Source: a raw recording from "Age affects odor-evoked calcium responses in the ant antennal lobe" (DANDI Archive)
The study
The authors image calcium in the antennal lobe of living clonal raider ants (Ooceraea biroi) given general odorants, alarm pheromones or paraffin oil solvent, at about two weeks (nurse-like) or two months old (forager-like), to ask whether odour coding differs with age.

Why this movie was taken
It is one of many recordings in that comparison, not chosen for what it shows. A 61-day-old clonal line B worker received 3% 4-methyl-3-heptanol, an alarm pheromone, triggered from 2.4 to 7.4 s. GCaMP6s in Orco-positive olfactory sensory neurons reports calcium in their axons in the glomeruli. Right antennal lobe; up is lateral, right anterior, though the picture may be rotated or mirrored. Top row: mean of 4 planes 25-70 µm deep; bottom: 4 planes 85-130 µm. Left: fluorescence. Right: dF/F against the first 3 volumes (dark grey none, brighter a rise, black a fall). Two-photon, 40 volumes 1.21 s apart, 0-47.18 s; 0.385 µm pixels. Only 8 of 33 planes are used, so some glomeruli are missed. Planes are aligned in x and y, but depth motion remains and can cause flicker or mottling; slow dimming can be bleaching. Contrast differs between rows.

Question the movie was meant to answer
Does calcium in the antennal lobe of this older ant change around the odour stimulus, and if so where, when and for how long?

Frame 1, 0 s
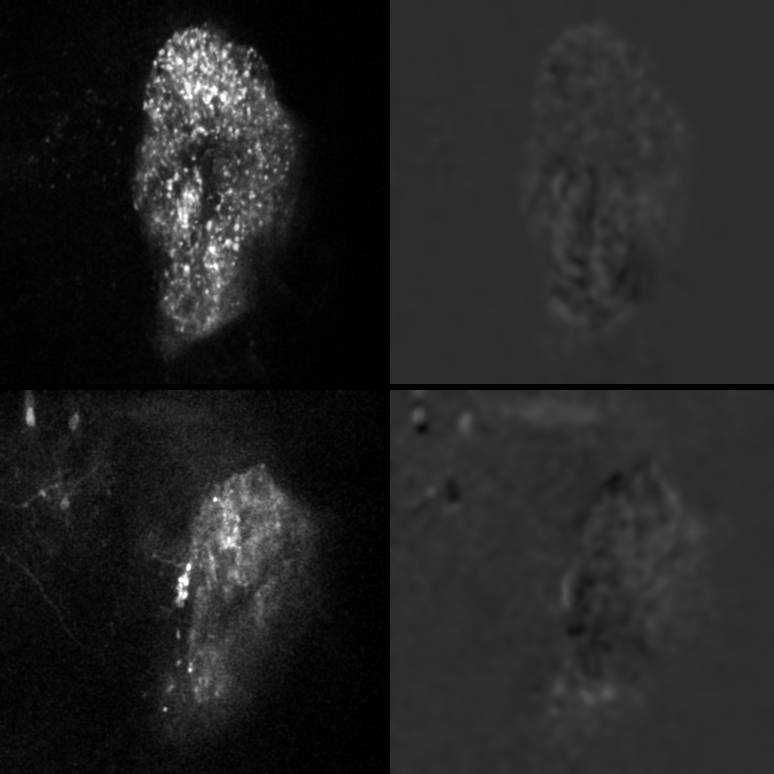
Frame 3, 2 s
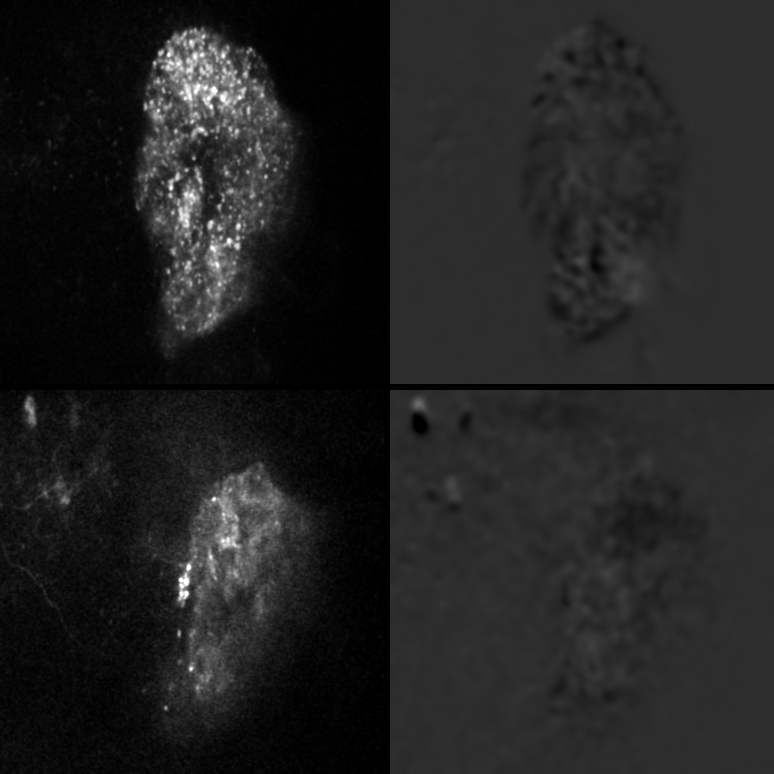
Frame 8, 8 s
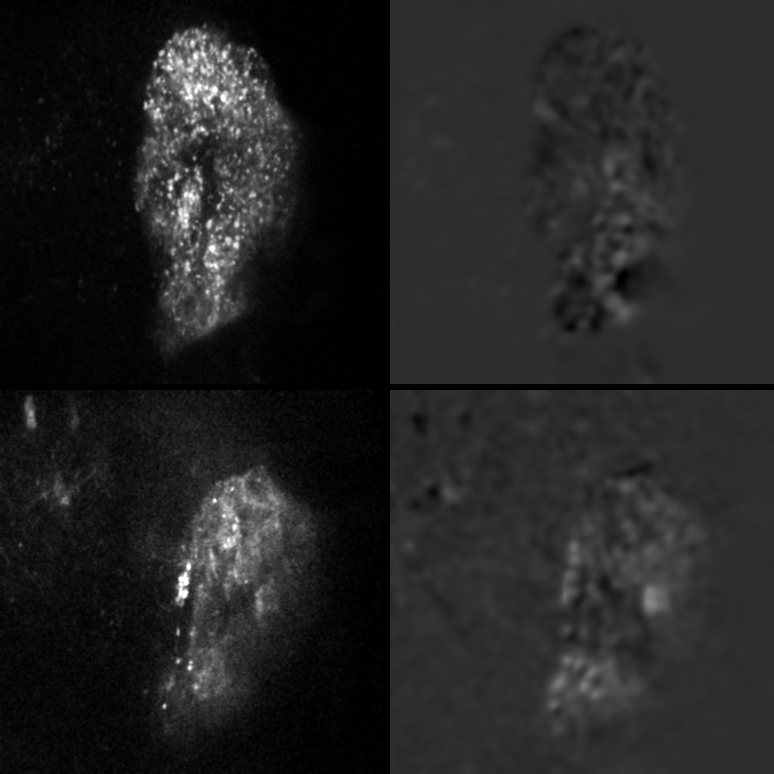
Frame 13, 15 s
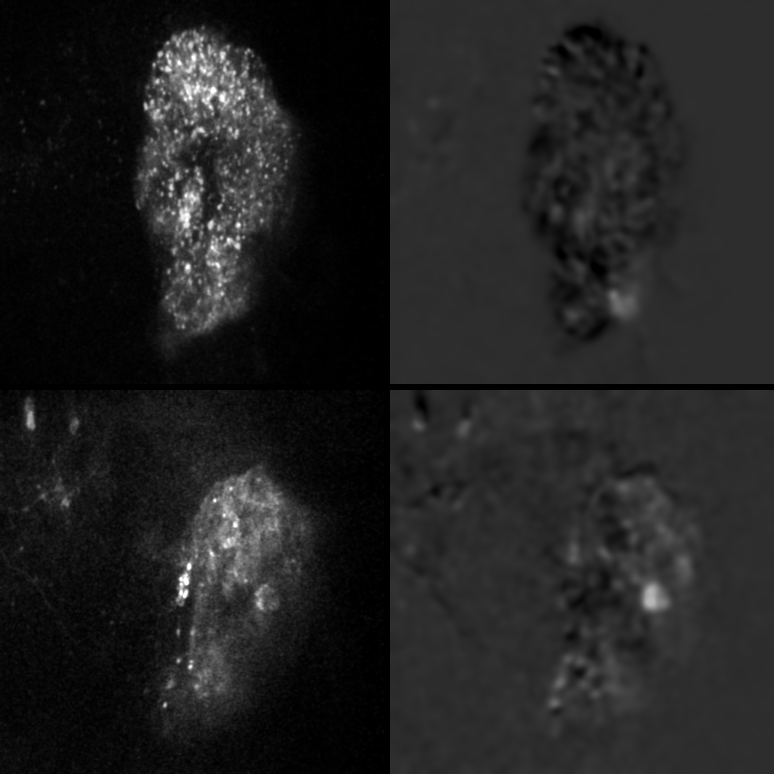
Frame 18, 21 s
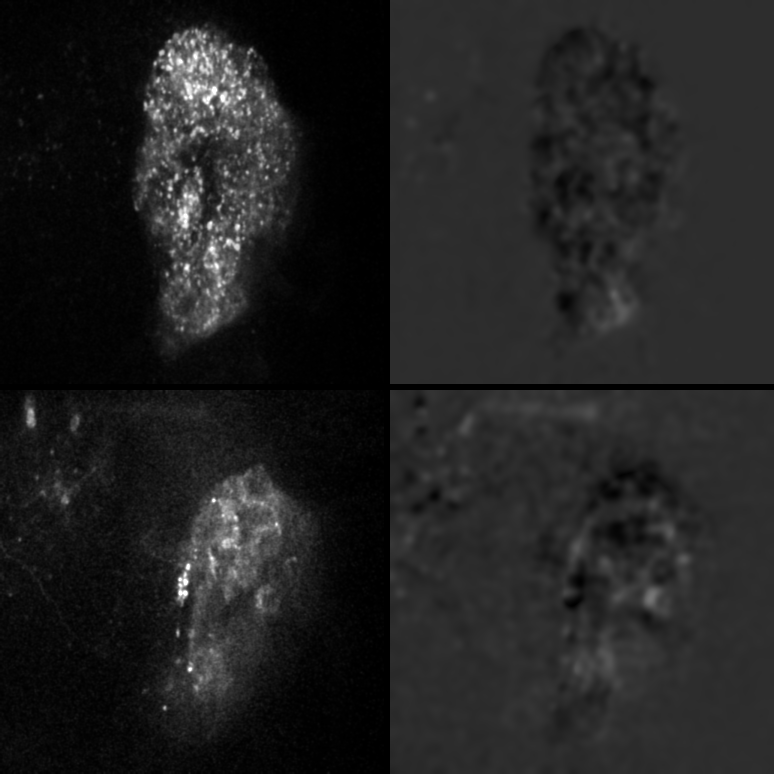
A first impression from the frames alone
Out-of-lobe landmarks give a built-in position control that favours calcium in the anterior glomerulus. Frames: the faint band lateral to the lobe is present at 0 s, disappears, returns from about 21 s, is clear at 24-34 s, and is weakly present at 46 s. The anterior glomerulus shows no distinct gain at 0 s, a clear gain at 24-31 s, and little at 46 s, although the band is present each time. Inference: tissue at partly matching depth has different glomerular brightness before, during and after the putative response, which sliding alone explains poorly. The match is imperfect, because the lobe's lateral rim is dark at 24-34 s but not at 0 s.

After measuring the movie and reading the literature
One glomerulus likely responds; outside landmarks help little
In one older ant, one spot in the smell centre brightened in both alarm-pheromone recordings and not in its solvent recording, more than position shifts readily explain, but the faint band beside the brain proposed as a position check is a poor gauge of depth.

The question is whether a glomerulus in the anterior deep antennal lobe of a 61-day-old clonal raider ant brightens because its sensory axons respond to 4-methyl-3-heptanol, or because the brain slid in depth. The reader's decisive test, depth from the full stack, cannot be run here. The reader's substitute, a faint band beside the lobe, largely fails.

What was described is there. The band is present at 0 s, gone in the next volume, weak until about 19 s, strong at 23-35 s and present at 46 s. The glomerulus is at 0.172 at 0 s, higher in 9 of 9 volumes of frames 20-28, and 0.179 at 46 s. Only one baseline volume carries the band.

The band is not tied to the lobe. In the paraffin movie it blinks off in single volumes while the lobe looks similar; in both movies its jumps are unrelated to overall lobe change, although in paraffin they do relate to the rim (rho -0.48). Late volumes in the main movie have starting band strength with a displaced lobe. It is absent from the same-ant replicate.

Calcium is nevertheless the better explanation, on other evidence. Brightness jumps 39% between 7.3 and 8.5 s with landmarks nearly still. An onset scan not told the odour time picks frame 8. Matched on lobe structure, the site gains 1.38-fold early and 1.28-fold later; the same ant's other odour movie gives 1.35 and 1.27; its paraffin movie 0.98 and 0.75. That is 2 of 2 odour movies and 0 of 1 control, in one ant. Two other old ants show no gain at this image position, but glomeruli were not matched.

Several measurements count against a purely neural reading. Landmarks predict about a third of the variance; the second body tracks the glomerulus during the response (detrended r 0.58); the site drifts down 25% in paraffin; 3-6% of patches in the odour movies also rise; the replicate has a noisy baseline and blurred onset. Some of the amplitude is probably position.

Averaging four planes 15 um apart and aligning each only in x and y could create or exaggerate such a gain if tissue moved between planes. The landmark-still onset and paraffin control make this unlikely as the whole cause, not impossible. That the rise is calcium, and what tissue the band is, are inferences.

The source paper already reports alarm-pheromone responses of single glomeruli in old ants, and activity-independent references for motion are established. What is left is an ordinary check of an expected response in one ant, and a warning about this landmark.

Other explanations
1. Glomerulus slid into the sampled planes (about 12%). For: rim and core fade; planes here are 15 um apart; landmarks predict part of the trace (R2 0.32) and body 2 tracks it during the response (detrended r 0.58); other tissue patches also rise. Against: onset at frame 8 without landmark change, repeat in the same ant, no gain in paraffin, no change when the band blinks off.

2. Band is a depth gauge tied rigidly to the lobe, as the first reader needs (about 10%). For: co-varies with the second body (0.83); slow inverse relation to rim and core (rho -0.67, -0.71); in paraffin its changes correlate with rim changes (-0.48, p 0.002). Against: band jumps do not track overall lobe image change in either movie (rho 0.02, 0.01); paraffin blinks in frames 21, 28, 33 with a similar lobe; same band strength with a displaced lobe in frames 35 and 40 (rim 0.156, 0.134 against 0.224).

3. Scan or display artefact for the band (about 5%). For: horizontal and near the frame edge. Against: finite width, slight tilt, variable thickness, varies with the bodies.

4. Bleaching or dF/F artefact for the glomerular gain (under 3%): these give falls; the gain is in raw fluorescence.

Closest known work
Nearest: PMC11265976 (opened): same dataset, alarm-pheromone responses of single glomeruli in old ants. Left over as new: only a post hoc position check on one ant, of which the band part failed.

PMC7318612 (opened in part): estimates z displacement from an activity-independent marker (dye-filled vessels) and corrects GCaMP traces. Same principle; differs by separate colour, reference volume and about 0.1 um accuracy, in mouse cortex.

PMC9518861 (opened in part): removes motion from GCaMP with an activity-independent channel; same logic, second fluorophore in the same cell in worms.

PMC12214772 (not opened, abstract only): two-photon imaging in a freely moving animal with motion as the confound.

Ref. 18 of the source, its earlier ant study, was searched for and not found in the open set.

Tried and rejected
Band against glomerulus over frames 1-30: rho 0.08, uninformative because time is confounded; within frames 8-30 rho is -0.66, which detrending turns to 0.22. A model with the whole-lobe mean gave R2 0.82 but is circular, as that mean contains the glomerulus and global gain; redone with out-of-lobe features. Adding rim, core and time to the landmarks gave 0.37, and with the step 0.56, below the step alone. Band y-position, 20-26 px, showed no clear trend. Depth estimation from the full stack, the reader's proposed test, could not be run. Positive controls: the same difference map shows the young ant's massive 3-hexanone response and the same-ant replicate spots.

